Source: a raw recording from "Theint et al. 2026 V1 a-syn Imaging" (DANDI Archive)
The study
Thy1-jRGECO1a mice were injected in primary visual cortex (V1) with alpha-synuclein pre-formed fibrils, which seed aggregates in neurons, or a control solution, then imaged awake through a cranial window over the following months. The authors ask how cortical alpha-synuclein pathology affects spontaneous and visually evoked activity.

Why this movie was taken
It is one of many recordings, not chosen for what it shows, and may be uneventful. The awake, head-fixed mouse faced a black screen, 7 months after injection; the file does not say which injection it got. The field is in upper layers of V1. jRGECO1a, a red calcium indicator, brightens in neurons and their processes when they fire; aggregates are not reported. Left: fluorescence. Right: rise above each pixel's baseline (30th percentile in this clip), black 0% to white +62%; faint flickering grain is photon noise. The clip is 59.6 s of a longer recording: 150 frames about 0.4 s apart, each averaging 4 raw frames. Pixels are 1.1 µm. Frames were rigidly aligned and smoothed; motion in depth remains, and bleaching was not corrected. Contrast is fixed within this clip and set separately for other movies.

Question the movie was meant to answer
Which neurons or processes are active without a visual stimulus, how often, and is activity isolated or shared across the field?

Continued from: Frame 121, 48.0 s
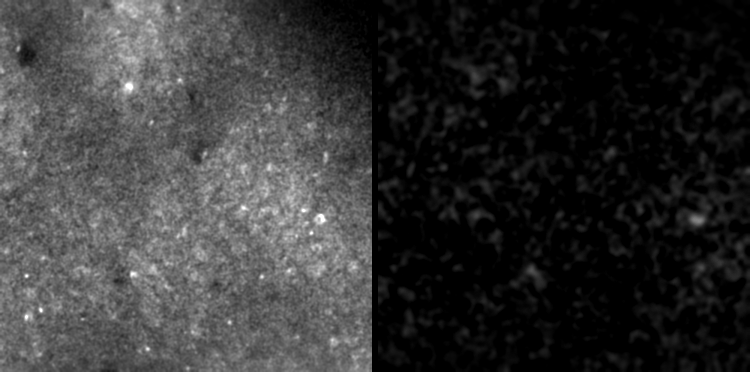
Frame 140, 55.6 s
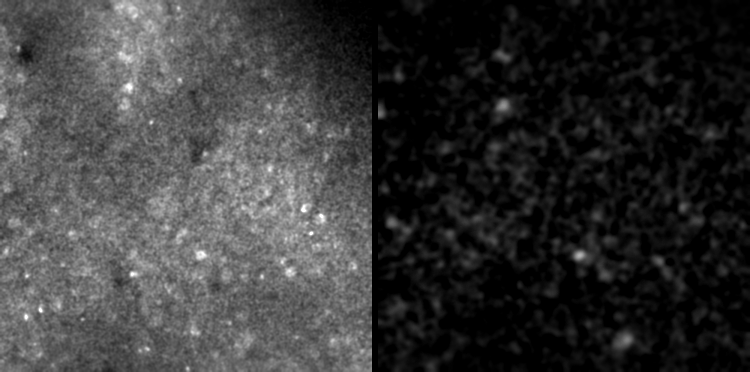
A group of pyramidal neurons fires together for about 1.6 s around 53.2 s, the clearest return of the recurring set. Before that, the network shows weak, shifting signals, with a few stronger single cells at 51.6-52.0 s. The group then builds from a neuropil low: the recurrent corner neuron is raised at 52.4 s, the lower-middle neuron and its ring-like neighbour join by 52.8 s, and these reach 55-75% at 53.2 s with two or three other somata. The corner and lower-middle neurons hold through 53.6 s and are still raised at 54.0 s.

These two cells also overlapped at 1.2-2.0, 10.8-12.4, 15.6-16.4 and 38.8-40.4 s, and the ring-like neighbour took part at 15.6-16.4 s. Repeated co-activation over more than 130 µm suggests a common input or recurrent links among selected cells. The neuropil is near its average through the burst, so this is not a field-wide event.

The cells decay over 53.6-54.4 s at different rates, as spiking stops, and the neuropil falls too, with the tissue structure unchanged. At 55.6 s weak activity returns in other somata, including one just beside the lower-middle neuron.

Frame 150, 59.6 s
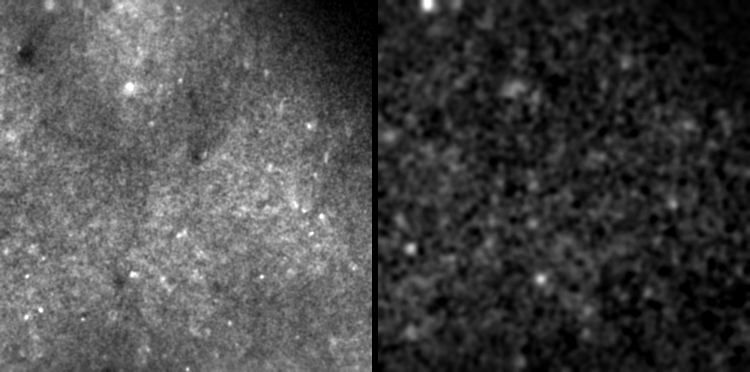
The network stays sparse and then ends the clip with isolated neurons on a broad neuropil rise. The somata raised at 55.6 s are lost by 56.4 s. One neuron near the upper edge starts then and is brighter at 56.8 s, just as the neuropil falls nearly everywhere, so its activity is plainly not shared; it is the same cell that was strong at 40.4-41.2 s. At 58.4 s a cell on the opposite upper side flashes and leaves a trace at 58.8 s, as calcium clearance would, while another near the far edge strengthens.

By 59.6 s these are weak, and different spots are raised, two in the lower half and one at the upper border, where frame alignment makes it less certain. The neuropil is then about 7% above average, as high as at 35.2 s, with few strong somata. The fixed points and vessels still match their earlier appearance, so shared input to axons and dendrites is the likelier cause.

Over the minute, most cells fire briefly and on their own schedules. Against that background a small set including the corner and lower-middle neurons fires together five times, and broader shared episodes occur at 1.2, 35.2, 38.8 and 46.0 s.

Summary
Upper-layer V1 pyramidal neurons report spiking through calcium entering their cytoplasm and binding jRGECO1a. In Thy1-jRGECO1a mice the signal halves in about 0.11-0.18 s after visual responses (PMC6181368), so one-frame flashes fit brief bursts and signals lasting a second or more need continued spiking. In darkness, firing should mainly reflect recurrent and arousal-related input. Over the minute most neurons fired briefly and separately. Against that, a small set fired together repeatedly: a corner neuron and a lower-middle neuron about 135 µm apart overlapped at 1.2-2.0, 10.8-12.4, 15.6-16.4, 38.8-40.4 and 52.4-54.0 s, joined in some episodes by other corner cells, a lower-edge cell or a ring-like neighbour. Broader groups rose with the neuropil at 1.2, 27.6, 35.2, 38.8 and 46.0 s. The neuropil fluctuated by several percent, rising weakly without strong somata at 14.0, 34.4 and 44.0 s and dipping at 12.8, 20.0, 25.6 and 37.2 s. Fixed bright points, vessels and background texture stayed in place throughout, so no large change of focal plane explains these events; small movements remain possible. The minute showed no sustained trend.

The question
Largely, for this one field. Scattered pyramidal somata are active without a visual stimulus. Among 46 clearly responsive sites, usually about two were active in any frame, each site had typically two to five episodes in the minute, and about half of the strong episodes lasted 0.8 s or less. Several sites recur, including a side neuron at 21.6, 23.2, 30.4, 33.6 and 46.0 s. One elongated structure, about 28 µm long and active at 6.0-6.8 and 36.0 s, is the clearest single process. Activity is mostly isolated, as with the lone soma at 31.2 s. Sharing takes two forms: the recurring corner and lower-middle set, and broader episodes tied to neuropil rises. No burst engages most of the field's cells. With the injection unknown and no comparison animal, the clip says nothing about the effect of alpha-synuclein.

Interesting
First, the same two neurons fire together five times in a minute, and their correlation (0.75) exceeds what shifting the cells' activity in time produces. They may belong to a recurrently connected ensemble or share an input; spontaneous ensembles are known in layer 2/3 of awake mouse visual cortex (PMC8376248). My confidence is high that they are co-active here, moderate that they belong to a wider ensemble, and low about its wiring. Longer recordings should show whether membership repeats, and stimulating one member could test coupling.

Second, the recurring set does not follow the neuropil, whereas the number of active somata across the field does, moderately (correlation 0.48). Cortex may therefore carry a field-wide input and a separate local drive at once. The fixed points do not brighten with the neuropil, which argues against illumination flicker. My confidence is moderate. Pupil size, running and a calcium-insensitive marker recorded together would test whether arousal or residual movement sets the field-wide part.

Third, fine bright points persist and do not follow calcium in the surrounding neuropil. That suits unresponsive indicator trapped in lysosomes, described for jRGECO1a (PMC4846379) and in Thy1 lines (PMC6181368), better than cross-cut processes; lipofuscin is also possible. Their identity is still a guess. Spectral imaging and LAMP1 staining would distinguish these options.

